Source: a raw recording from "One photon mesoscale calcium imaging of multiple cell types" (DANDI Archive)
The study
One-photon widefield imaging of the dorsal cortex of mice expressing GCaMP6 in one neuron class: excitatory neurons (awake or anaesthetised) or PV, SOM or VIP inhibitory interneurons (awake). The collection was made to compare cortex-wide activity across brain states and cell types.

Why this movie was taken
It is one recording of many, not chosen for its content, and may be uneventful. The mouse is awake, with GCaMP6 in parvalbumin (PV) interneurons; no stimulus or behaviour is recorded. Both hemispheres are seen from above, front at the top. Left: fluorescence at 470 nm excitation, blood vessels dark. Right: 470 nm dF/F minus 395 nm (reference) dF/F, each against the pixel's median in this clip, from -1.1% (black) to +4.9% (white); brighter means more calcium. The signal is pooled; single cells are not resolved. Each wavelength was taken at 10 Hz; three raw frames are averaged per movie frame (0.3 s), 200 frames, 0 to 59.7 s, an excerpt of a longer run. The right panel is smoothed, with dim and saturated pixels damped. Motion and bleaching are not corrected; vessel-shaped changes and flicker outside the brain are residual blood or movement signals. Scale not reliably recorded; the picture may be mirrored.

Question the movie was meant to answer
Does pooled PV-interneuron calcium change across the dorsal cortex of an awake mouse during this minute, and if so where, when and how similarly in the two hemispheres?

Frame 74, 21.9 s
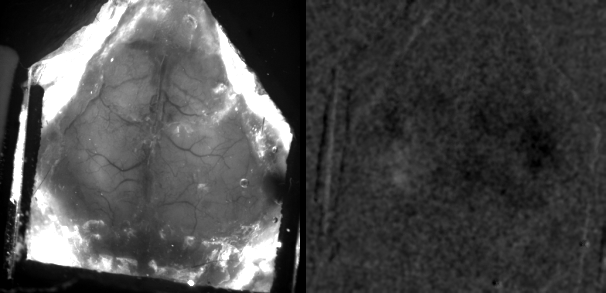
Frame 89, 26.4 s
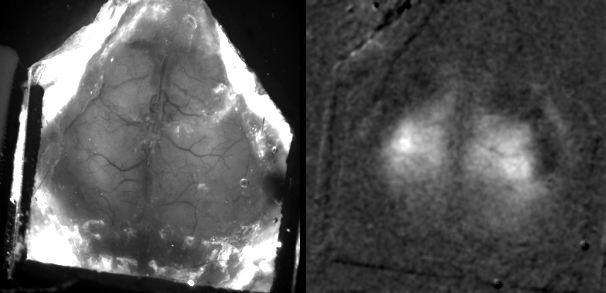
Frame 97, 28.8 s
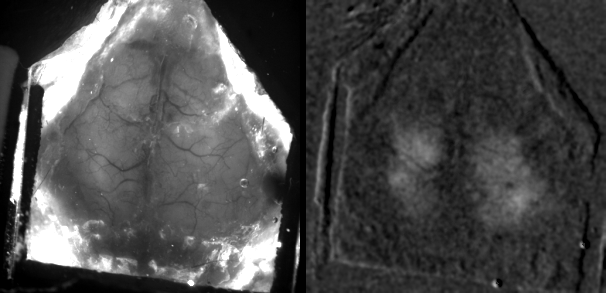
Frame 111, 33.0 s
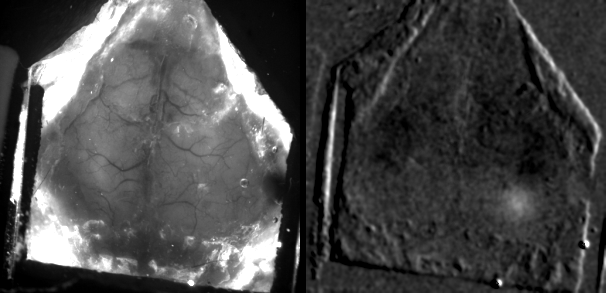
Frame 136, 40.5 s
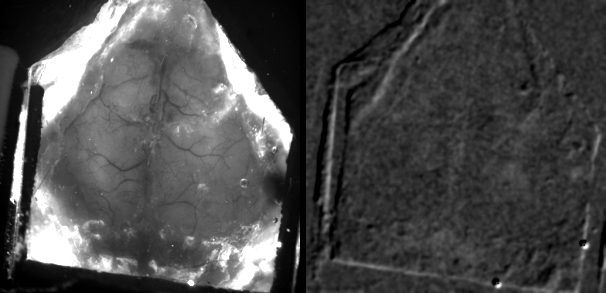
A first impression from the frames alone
Shared PV volleys end in the same direction, with the posterolateral border the last to let go. Seen: three shared central bouts leave posterolateral remnants. After the 20.4-20.7 s patches, a small posterolateral patch remains at 21.9 s on the partner side. After the 26.4-27.0 s volley, the strongest residual signal on the formerly dominant side moves backward and is posterolateral at 28.8-30.6 s, and the partner also shows a second posterolateral spot at 28.8 s. After 44.1 s, activity shrinks to a posterolateral spot on the partner side at 45.3 s. The notes treat these as separate leftovers. The partner-side spot occupies nearly the same place at 21.9, 28.8, 44.1 and 45.3 s. Known: one sensor in one cell class should decay at a similar rate across areas. Inference: PV cells at this border receive later or longer excitation, or activity spreads outward from limb/trunk cortex toward parietal cortex. Blood absorption that is strongest centrally could mimic an earlier central fade.

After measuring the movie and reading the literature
Inhibitory activity bouts fade last at the back
In one awake mouse, three bursts of inhibitory-neuron activity faded later at a spot towards the back of the touch cortex than at its middle, but the two sides used different spots, one spot lit up again by itself, and two other mice showed no consistent order.

The claim is that shared bouts of parvalbumin-interneuron activity end in one direction, with the posterolateral border of somatosensory cortex last on both sides. Four tests it needs cannot be run here: 10 Hz frames, more bouts from this mouse, behaviour, and an independent blood correction. The test in other mice came out against it: 0 of 2 other PV mice show a significant whole-clip posterior lag. By single bouts, PV02 is later behind in 5 of 8 and PV03 in 2 of 5; in PV02 medial sites do the same.

In this mouse the remnants are real. At the two reported sites half-decay is later than at the centre in 6 of 6 side-bouts, in both the corrected and the 470 nm signal. Half of these delays are below one averaged frame, and the sites were chosen from the same bouts. The left spot returns within about 5 px. A control over directions supports some order beyond the chosen bouts: sites straight behind are later in 6 of 8 cases, lateral in 2 of 7 and anterior in 1 of 7; but medial sites are later in 6 of 7, so the late zone is not just the posterolateral border.

Several measurements go against a shared, directed ending. The spots are not mirror partners, and the mirror of the left spot has no delay. Centroids do not consistently move back at 3.9, 13.2 and 17.4 s; automatic detection gives 12 of 18 or 11 of 19. No remnant is visible on the right after the first bout. The right spot, after fading, rises again to 1.9% without a central event: renewed activity, not slow release.

Motion is at most 0.08 px. The implied 395 nm dip is similar at all four sites, so a stronger central blood signal is not evident, though 470 nm also carries blood absorption. Averaging, clipping and the clip-median baseline can change the size of delays but would hardly make a blob that lasts many frames.

What is seen is a later posterior fade in one mouse over one minute. What is inferred is why: my best reading is several partly independent sites, with a travelling sequence the main rival. Area identity and behavioural cause are untested. A parietal module behind trunk cortex is known and could fit.

The nearest known result I opened is somatomotor-to-visuoparietal lag in Thy1 mice under anaesthesia, at up to 0.08 s. What remains new is the PV, awake, end-of-bout case, in one animal. No source paper was found.

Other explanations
(1) Directed sequence, anterior/lateral to posterior/medial, in this mouse (about 20%). For: site-direction control, whole-clip asymmetry, half-decay maps. Against: centroid not consistent over bouts; 0 of 2 PV mice; the right re-ignition has no central event before it. In PV02/PV03 the big bouts start later at the right posterolateral focus (+0.96, +0.76 s) but end earlier (-0.91, -0.57 s).
(2) Slower sensor or cell decay at posterior sites (about 5%). Against: left posterior falls with the centre at 13.2 s (-0.02 s); the right spot rises again.
(3) Blood signal or its subtraction as main cause (about 10%). For: implied 395 nm dips 1.4-1.8% after the 26 s volley and subtraction lengthens tails (right quarter-decay 28.65 to 30.41 s). Against: the dip is similar at all four sites; 470 nm alone keeps 6 of 6. But 470 nm itself contains blood absorption, so this is not a clean test.
(4) Selection of three favourable bouts and favourable sites (about 5% as whole explanation). For: see failures in (a)-(c) of the observation. Against: the direction control uses all bouts.
(5) Movement: unlikely; measured shift at most 0.08 px.
Projection, averaging and excerpting: three-frame averaging gives 0.3 s steps, so many delays are sub-frame interpolations; smoothing blurs sites; the clip median sets the baseline and display clips the 26 s peak. These can distort delay sizes, and the one-minute excerpt limits the count; they would not by themselves create a blob lasting many frames or the re-ignition.

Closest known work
Nearest, opened: PMC5648115: GCaMP6 widefield, awake and anaesthetised; somatomotor cortex leads and visual/parietal lags by up to 0.08 s under anaesthesia, and the delay map deteriorates on waking. Same: somatomotor-to-parietal order. Differs: Thy1 mice, delta band, shorter lags, mainly anaesthesia. What is left as new: PV signal, awake, at the end of bouts, in one mouse.
PMC5401891 (opened): voltage imaging of pyramidal cells; a somatosensory-to-visual motif that becomes rarer towards waking. Differs in cell class and state; propagation, not offset.
PMC13537763 (opened): area A, a parietal module just behind S1 trunk, responds to several body parts and represents posture. Possible identity; no decay timing.
PMC10120783 (opened): Thy1 widefield during locomotion; after spontaneous stopping, M2 stays raised. Region-specific offset, but frontal and excitatory.
PMC8385384 (opened): optical-flow method for widefield.
PMC7026117 (not opened, abstract): spontaneous motifs in limb and barrel cortex.

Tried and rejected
Image loading failed once. The fixed-threshold centroid detector gave missing values in PV02/PV03; replaced by event-relative thresholds, whose printout was cut in SLC08. In a check, PV02 gave fall-peak 9 of 15 backward and PV03 6 of 14. Long plateaus in PV02/PV03 make half-decay unstable. A check stopped before VIP11 right. The 3.9 s and 7.5 s posterior delays rest on 0.3-0.6% signals. Regression blood correction was not done: slopes of 470 on implied 395 were near zero or negative. Seed maps with global signal removed contain forced negative values. Tests needed but not possible here: unaveraged 10 Hz frames, more runs of PV05, behaviour video, independent blood correction.

